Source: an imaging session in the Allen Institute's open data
# Visual cortex keeps signalling change after a mouse quits, but dips briefly when it collects a reward

For 45 minutes this mouse reported changes in a stream of photographs. Then it stopped answering, kept running, and let the next 85 changes pass. Excitatory neurons in its visual cortex carried on, marking each new picture about as clearly as when it had earned water. Their worst moments came instead just after the mouse succeeded. For two flashes after a rewarded change, the earliest-firing cells responded at a third of their usual strength.

The unrewarded last quarter of an hour shows what these cells do when no answer, halt or drink follows a change. It separates two things that merge in a working animal: a fast adaptation that belongs to the picture, and a brief suppression that belongs to the behaviour.

## The circuit and the experiment

The primary visual cortex (V1) receives the eye's signals through the thalamus and passes them to higher areas, including its neighbour, the lateromedial area (LM). In both, excitatory cells of layer 2/3 talk mainly to other parts of cortex, while those of layer 5 also reach structures below it.

Two-photon imaging followed 373 excitatory cells in one five-month-old male, about eleven times a second, using the calcium indicator GCaMP6f. V1 was sampled at depths of 69, 175 and 361 µm (38, 110 and 69 cells) and LM at 175 and 373 µm (92 and 64 cells). The two deep planes probably lie in upper layer 5 and the others in layer 2/3. Cells were found by their activity, so silent ones are missed. Activity here means calcium events, which mostly reflect bursts. Under similar conditions, single spikes are often detected less than a tenth of the time (Huang et al., 2021, eLife).

One of eight photographs flashed for 0.25 s every 0.75 s, repeating until another replaced it. Licking at the change earned water. Occasionally a flash was left out. The mouse knew these pictures from 32 earlier sessions and was free to run. Five minutes of grey screen came before and after the hour-long task, and ten showings of a 30-second film ended the session.

About half the cells, 198, distinguished among the pictures, where chance would give about four. Of these, 173 also fired at a consistent moment in the flash cycle. The 113 that fired within 0.35 s of picture onset are called onset cells below, and the other 60 late cells. Responses are to each cell's best picture, and "later repeats" means the fifth flash onward.

## 1. The change signal outlasts the behaviour

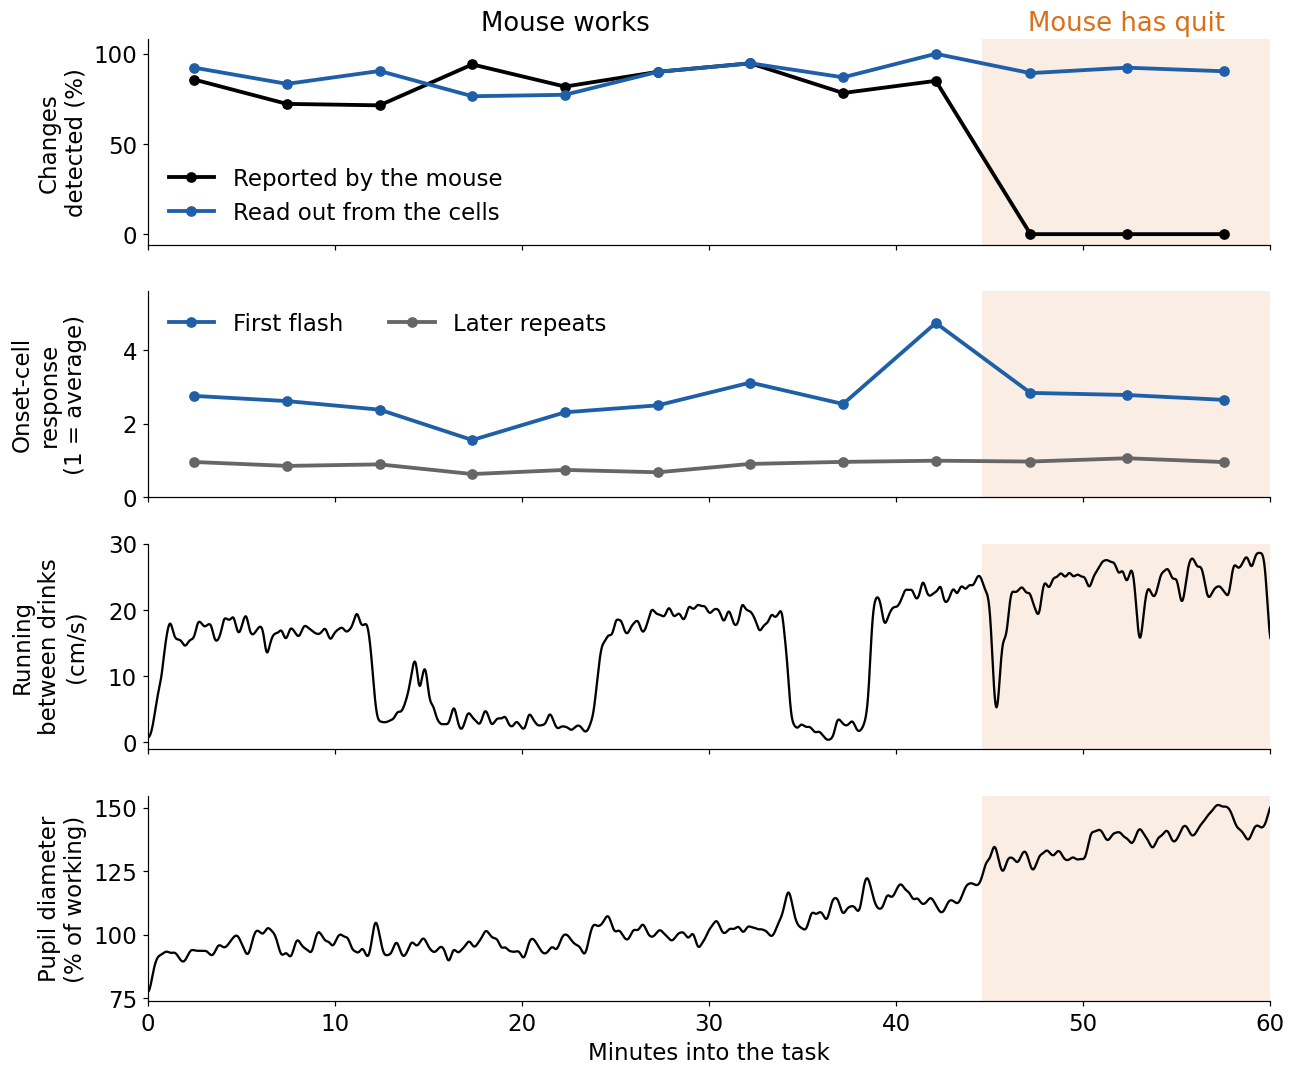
*The mouse's reports collapse at minute 45, while the cells' change signal continues. Running speed and pupil size begin climbing before it quits.*

While working, the mouse caught 151 of 181 changes (83%), typically licking after 0.40 s, and began licking on only about 8% of repeats. After collecting about 1.1 ml of water, it caught none of 85. It was not drowsy. Its pupil, widening since about minute 34, was now 38% above its working diameter. It ran at 24 cm/s, close to the 22 cm/s reached between its last drinks.

The cells still separated new pictures from repeats within the first third of a second. A linear readout of the population, fitted during work and tested on other trials, detected 88% of changes with false alarms set at 5%. The same readout detected 91% after quitting, with 6% false alarms. Picture identity could be read from 98% of later repeats during work and more than 99% afterwards. Onset cells answered a new picture with 3.1 times their average response when the mouse ran and worked, and 2.7 times when it ran and ignored the task.

During work, the mouse alternated between running and near rest in blocks of 4 to 12 minutes. First-flash responses were about 40% larger in running blocks (95% interval 14 to 72%), although pupil diameter differed by only 3%. Without the final six-minute run, that gain was an uncertain 20%. The readout caught 94% of changes during running and 79% at rest, yet the mouse scored about 83% in both. The cortical signal only modestly separated its hits from its occasional misses (0.65, on a scale where 0.5 is chance and 1 is perfect).

Two observations qualify the signal's independence from the task. First-flash responses peaked in that final run, at 4.5 times average, and fell by nearly 40% on quitting, so participation may add something. And the mouse still slowed slightly at changes it did not report, by about 1.4 cm/s, which hints that it noticed them.

The change signal therefore needs neither report nor reward, and the decision to use it is presumably made elsewhere. In other work, mice perform best at intermediate pupil size and movement (Hulsey et al., 2024, Cell Reports). This mouse ended at the high extreme of both. Satiety may explain its quitting, but was not tested.

## 2. Responses dip for two flashes after a reward

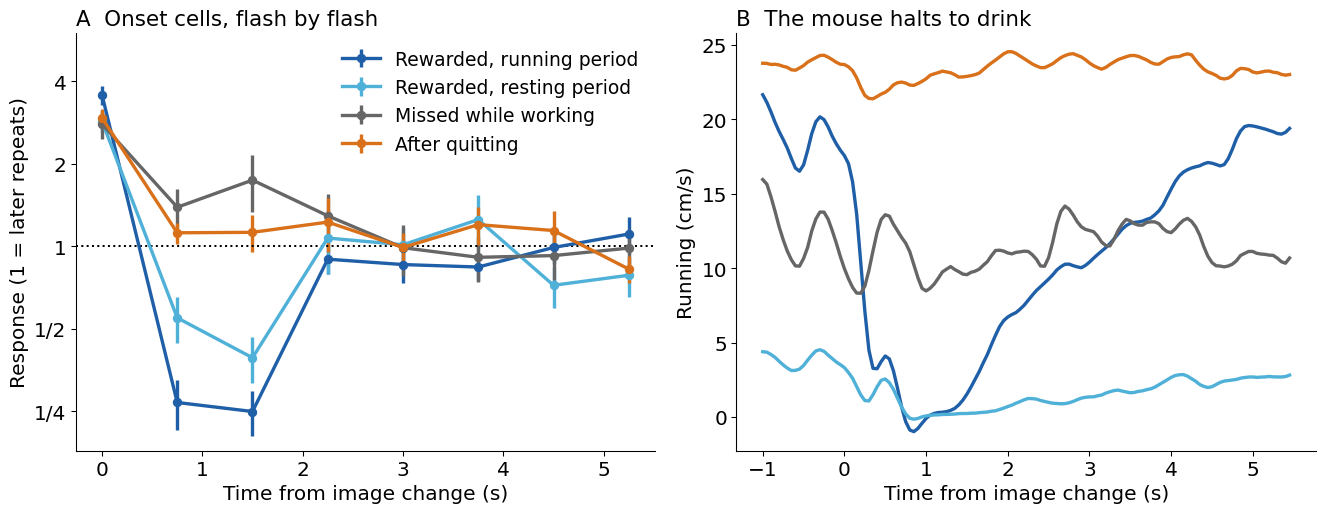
*Onset cells drop below their adapted level only after rewarded changes. Bars are standard errors across trials.*

After a rewarded change, onset cells answered the second and third flashes at 32% of their later-repeat level (95% interval 25 to 39%; 149 changes). The dip appeared in 103 of the 113 cells, in both areas and in deep and superficial planes. The summed activity of all 373 cells fell less, to 60%. By the fourth flash, 2.25 s after the change, onset responses were back to 95%. Information was lost along with amplitude: picture identity could be read from only 72% of the suppressed flashes, against 99% of the corresponding flashes after quitting.

Averaged over a session, this would look like adaptation that overshoots and recovers. Unrewarded changes show that it is something else. After quitting, a similarly large first response was followed by second and third responses at about 110% of the later level. After 28 changes missed during work, they were at about 150%. A strong first response does not by itself exhaust the cells, or the indicator.

Stillness may explain part of the dip. In resting blocks, responses after reward were 46% of their working average, not reliably below the roughly 60% seen when the mouse stood still without licking. In running blocks the dip went deeper, to 28%, as the mouse halted and its pupil narrowed by a tenth. Yet responses to 26 flashes during brief unrewarded halts showed no such suppression. Licking alone also fits poorly. Brief unrewarded licks did not suppress the next response, and the mouse was still licking five times a second when responses recovered.

An optical cause is unlikely, although movement in depth was not measured. The brain shifted 3 to 4 µm sideways during drinking, but the cells' resting brightness typically changed by about 1%, unrelated to the size of their dip. The eye stayed open. The dip was present in the fluorescence itself (41%) as well as in the events inferred from it.

One guess is that starting to drink briefly withdraws the gain that movement and arousal give to visual cortex, or adds a short period of inhibition. Reward, swallowing and stillness arrive together here, so their shares cannot be separated.

## 3. Onset cells mark a new picture, and most late cells do not

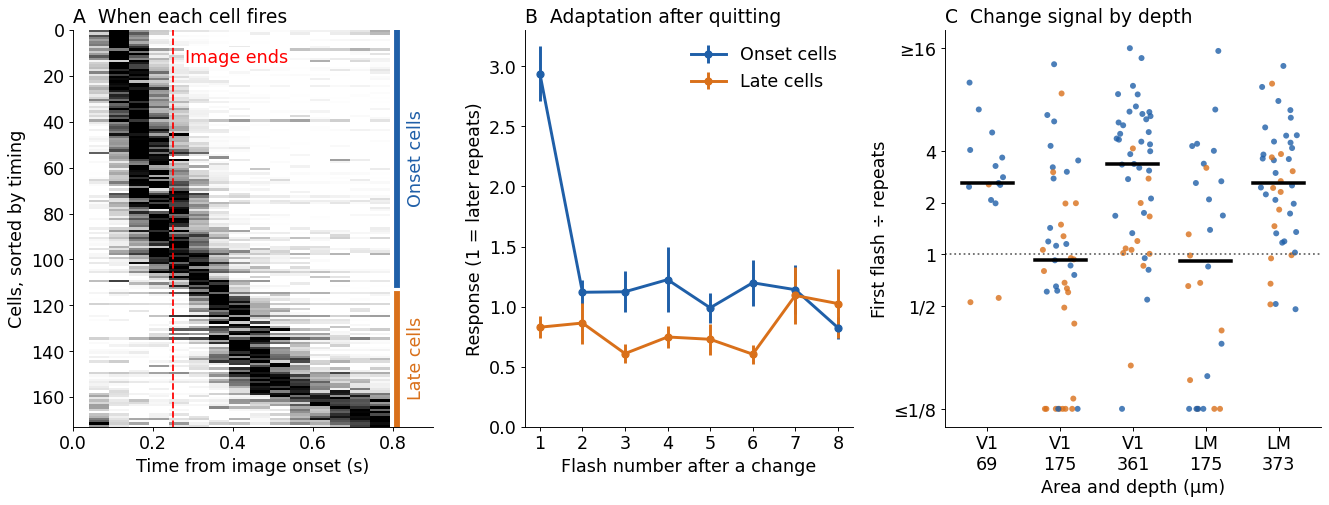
*A: timing of each cell's activity for its best picture. B: adaptation after quitting, free of rewards. C: each dot is a cell over the whole task, coloured as in B; bars are medians.*

A quarter-second picture set off activity lasting the whole cycle, carried by successive sets of cells. Onset cells fired at a median of 0.20 s. A second group of 45 fired at about 0.44 s, which is 0.19 s after the picture vanished. The matching delays suggest that this group responds to the picture's disappearance, although a single flash duration cannot prove it. Its cells did not fire when a flash was omitted, so they were not simply keeping time. Another 15 fired shortly before the next flash. Several of these kept firing through an omission, as if pictures normally hold them down.

The median onset cell gave 3.2 times as much activity to a first flash as to later repeats. The median late cell gave the same to both. Significant preference for the first flash appeared in 70 of 113 onset cells but only 9 of 60 late cells. Late cells in deep LM were an exception, with a ratio of 2.3. The contrast was smaller in fluorescence than in inferred events, 1.8 against 1.2, so its direction is more secure than its size.

Without reward, the onset cells' adaptation was nearly complete in one step: 2.9 times the later level on the first flash and 1.1 on the second. Recovery took longer than one missing flash. Across the task, stretching the grey gap from 0.5 to 1.25 s restored only about 40% of the lost response.

This is what synapses that weaken with use and recover over seconds would produce. A network built on such depression reproduces neural responses and mouse errors in this task (Hu et al., 2021, PLoS Computational Biology). On this account a new picture arrives through rested synapses, so the circuit needs no explicit comparison with the old one. Late cells may escape because they are driven partly by release from inhibition, though that is a guess.

## 4. The change signal is weakest at 175 µm, most clearly in V1

Depth predicted the change signal better than area did. The median first-to-repeat ratio was 3.4 in deep V1 and 2.6 in deep LM, but 0.9 at 175 µm in each. Of the consistently timed cells, 54 of 87 in the deep planes significantly favoured the first flash, against 14 of 71 at 175 µm. V1 at 175 µm was rich in late cells, 23 of 43, compared with 11 of 45 in deep V1. But onset cells alone also differed: 3.8 in the deep planes against 1.4 at 175 µm.

The difference persisted after quitting. In V1 it also held in the fluorescence itself (1.7 against 1.1), and survived stronger correction for light from surrounding axons and dendrites. In LM it nearly vanished in fluorescence (1.5 against 1.4), so it is less secure there.

There was no simple gradient. The 15 consistently timed cells at the very top of V1 behaved like deep cells, with a ratio of 2.6. Nor were the middle planes blind to change. Summed over all their cells, activity rose 1.4- to 1.5-fold on a first flash, against 1.9- to 2.5-fold elsewhere. Their cells also fired rarely, which makes individual ratios noisy.

Only two or three cells clearly favoured repeats. One, at 175 µm in V1, fired on just 1 of 34 first flashes of its best picture, but on 39% of later repeats. Other work finds both depressing and sensitizing excitatory cells in V1, depending on the balance of input from parvalbumin and somatostatin interneurons (Heintz et al., 2022, Nature Communications). A balance that varies with depth could produce this pattern, but no interneurons were recorded here.

## 5. Cells keep their picture and their timing while their strength shifts

Of 139 cells selective in the first 20 minutes, 104 (75%) had the same best picture in the last 20. Interleaved samples of similar size agreed for 86%, so noise explains over half of the apparent switching. Timing was steadier still. Between working and quitting, a cell's mean firing moment moved by a median of 12 ms, and 99% of 156 measurable cells stayed in their onset or late class.

Strength was less stable. Between the first and last quarter-hours, 74 of 173 cells more than doubled their response and 33 fell below half. Chance alone would put about 24 in each group, so the real shift was mostly upward, with no overall fatigue after hundreds of flashes of each picture. Faster running and rising arousal are likely contributors. However, the imaged fields also slid 10 to 22 µm sideways, and any accompanying change of focus would alter amplitudes. Response changes were only weakly related to changes in resting brightness (correlation 0.16), but drift cannot be dismissed.

A plausible guess is that a cell's connections fix which picture it answers and when, while the animal's state adjusts how strongly.

## 6. Few cells carry the familiar pictures, and a film recruits others

On a typical repeat, only 10 of the 373 cells produced an event; on a change, 18 did. Twenty cells supplied half of all detected task activity. Among consistently timed cells, 62% had only one picture that drove them above half their best response, and even that picture evoked an event on a median of 18% of flashes. The median cell produced 0.7 events a minute at 175 µm and 2.6 in the deep planes.

Many quiet cells were nevertheless visual. The film reliably drove 157 cells, including 84 of the 175 that had shown no picture preference. Picture-selective cells were no more likely to follow it (37% against 48%). Together, the two stimuli engaged 76% of the population. Half of all cells, 184, had their largest transient during the film, which occupied under 7% of the recording. Median event rates rose about 2.5-fold at 175 µm and 1.4-fold in the deep planes, even though the mouse stopped running during the first showing.

Narrow tuning may explain much of the silence, since eight pictures sample little of the visual world. Long familiarity also lowers excitatory activity in this task (Garrett et al., 2020, eLife). The film differs in motion, variety and familiarity at once, so it cannot decide between these causes.

## 7. On a blank screen, some deep V1 cells burst at spaced intervals

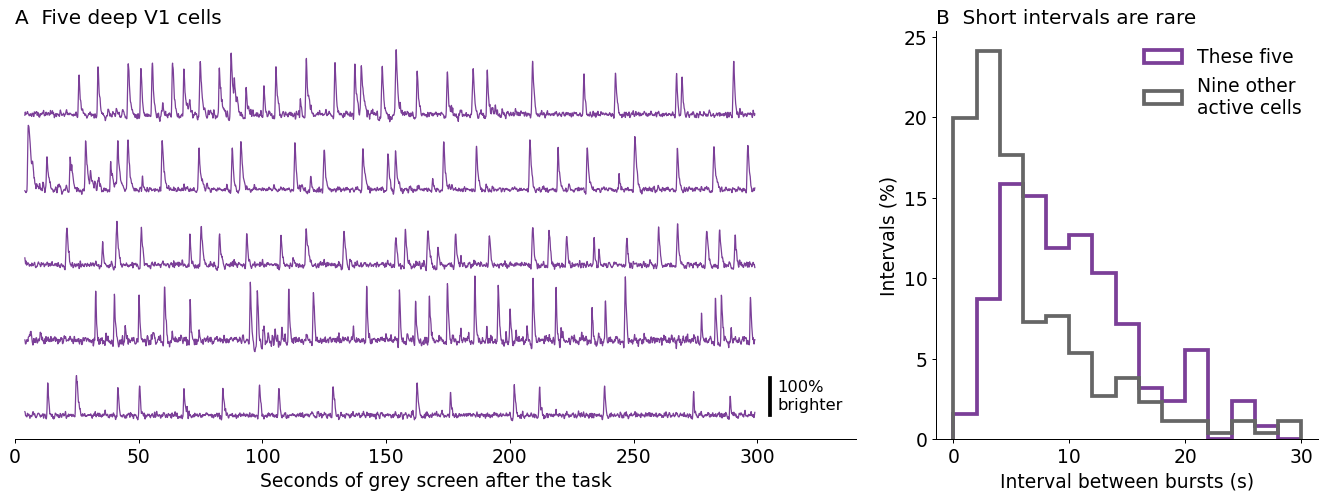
*Five deep V1 cells during the final grey period, compared with the nine other cells that were frequently active then.*

When the pictures ended and the mouse ran on before a grey screen, only 14 cells produced a dozen or more large transients. Five of them, all in deep V1, shared a distinctive pattern. Each brightened by about 75 to 130% for under a second, at a median interval of 9.7 s. Within a cell, these presumed bursts varied in size by only 16 to 33%.

The intervals were fairly even. Their standard deviation was 0.46 to 0.65 of their mean, where random events give about 1. Only 13 of 126 intervals were shorter than four seconds, against 26 expected even if bursts within two seconds of each other were undetectable. Among the nine other active cells, 44% of intervals were that short. Because the five were picked out for their regularity, this evidence is marginal and needs confirming in other mice.

The cells did not share a clock. Their bursts coincided 29 times, within the chance range of 14 to 32. Pupil size and brain position were flat around bursts, and running slowed by only about 1 cm/s. Together they burst 131 times, compared with 64 in the last five minutes of pictures and 27 in the opening grey period, when the mouse was mostly still.

Layer 5 pyramidal cells are known to develop a slow, calcium-dependent hyperpolarization after bursts (Roshchin et al., 2020, Scientific Reports). A plausible guess is that steady drive during running pushes these cells to burst, and each then recovers at its own pace. Whether that current lasts long enough to set a ten-second spacing is not established here.

Activity on grey also bears on omitted flashes. Only 16 cells fired significantly more during an omission than on the preceding flash. Thirteen of them, including two of these bursters, were also more active on the long grey screen than during the task. Their omission responses may simply be what they do when left without a picture. That agrees with electrical recordings in which visual cortical firing ramps through an omission without marking the expected moment (Nitzan and Buzsáki, 2025, Science Advances).

## What this session supports

In this mouse, a small and fairly stable set of cells named each picture, and one-step adaptation in the early responders marked when it was new. That signal survived the end of the task behaviour, was somewhat larger during running, and was followed by a brief suppression when the mouse collected water. These results rest on many trials, but on one animal and one episode of quitting. The depth differences rest on one field per depth and area, and every synaptic or cellular mechanism offered here is an inference from other work.

